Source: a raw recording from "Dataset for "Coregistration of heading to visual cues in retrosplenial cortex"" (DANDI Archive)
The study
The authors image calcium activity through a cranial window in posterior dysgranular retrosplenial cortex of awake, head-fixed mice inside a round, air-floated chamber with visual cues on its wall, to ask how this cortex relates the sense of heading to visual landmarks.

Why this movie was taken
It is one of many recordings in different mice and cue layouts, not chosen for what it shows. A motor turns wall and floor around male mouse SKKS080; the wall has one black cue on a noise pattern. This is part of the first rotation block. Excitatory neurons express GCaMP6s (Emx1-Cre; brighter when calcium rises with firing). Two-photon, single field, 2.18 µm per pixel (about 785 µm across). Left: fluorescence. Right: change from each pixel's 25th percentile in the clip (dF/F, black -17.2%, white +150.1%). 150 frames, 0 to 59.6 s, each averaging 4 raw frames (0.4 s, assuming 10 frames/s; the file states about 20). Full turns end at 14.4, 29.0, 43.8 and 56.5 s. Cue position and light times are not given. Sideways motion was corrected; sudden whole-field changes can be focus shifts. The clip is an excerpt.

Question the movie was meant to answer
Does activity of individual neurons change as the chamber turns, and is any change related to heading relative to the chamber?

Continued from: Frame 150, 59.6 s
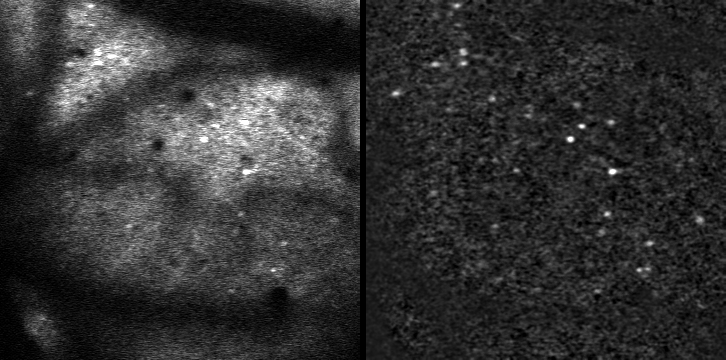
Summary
Retrosplenial cortex combines visual and head-direction signals; in freely moving mice about 12% of its recorded units were head-direction cells [PMC10932540]. Here the head is fixed, so the turning chamber supplies mainly visual rotation. GCaMP6s turns each burst into a flash that outlasts the spikes; strong flashes here typically took about 1.2 s to halve.

Throughout, firing passed between small, scattered sets of excitatory neurons, with active cells intermingled with silent ones and no wave crossing the cortex. Broader recruitment interrupted this near 5–6, 12.0, 30.4–30.8, 40.8, 45.6 and 48.4–48.8 s. Declines were graded, fitting brief shared drive and calcium clearance, though a steadily bright cell dimmed during several recruitments, so small focus shifts probably accompanied them. A lull followed at 36.8–37.6 s. Within this traffic one group kept returning: an upper-edge neuron, inner-end cells and some smaller-patch cells fired at 5–6, 19–20, 34–35 and 48–49 s. Sustained lower-patch and mid-patch activity opened the fifth turn, ending with smaller-patch recruitment at 59.6 s.

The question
Yes to the first part: individual activity clearly changes as the chamber turns. For the second, the movie gives positive but not conclusive evidence. The upper-edge neuron fired near 28–42° chamber heading on all four turns and stayed low elsewhere. About ten neurons were strongly raised near this angle on at least three of four turns, against three to eight at most other angles. In a second recording of the same field with the same cue layout, this group was again most active near 30–90°. Most other neurons gave no reliable repeat: the first-turn vessel-side pair and the mid-patch cell of 8.8 s never returned on schedule, and an outer-edge cell fired at widely different angles. One lower-patch cell repeated near 295° on two turns. The chamber often slows just before the group's angle, and no running or pupil record exists, so heading, a view of the cue, a mechanical event and movement are not fully separated.

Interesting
1. A recurring group shares one chamber angle although its cells are spread across both patches. It could encode heading, the cue's position, or the chamber's slow spot. Background texture also changes slightly there and again about half a turn later, where the group stays largely quiet, so focus alone does not explain it. Confidence in the recurrence is moderate to high; in its cause, low. Vary cue position and motor profile independently, and record running, pupil and depth.

2. Neurons about 20–40 µm apart often took over from one another (31.6–33.2, 45.6, 51.2–53.6 and 54.8–56.4 s). Neighbours may have different preferences or compete through local inhibition, but dense sampling could produce this by chance. The handovers are clear; their meaning is uncertain. Compare tracked pairs with time-shuffled activity, then perturb single cells optogenetically.

3. A dimmer-tissue neuron stayed bright for about 4 s and 70° of slow rotation (30.8–34.8 s), with no decline until the end, while others faded within a second or two. Sustained firing fits better than slow decay; it may integrate over time or have a broad heading field, but it did not repeat this at the same angle on the fourth turn. Confidence is low to moderate. Deconvolve faster recordings, or use voltage imaging, and stop the chamber mid-response.

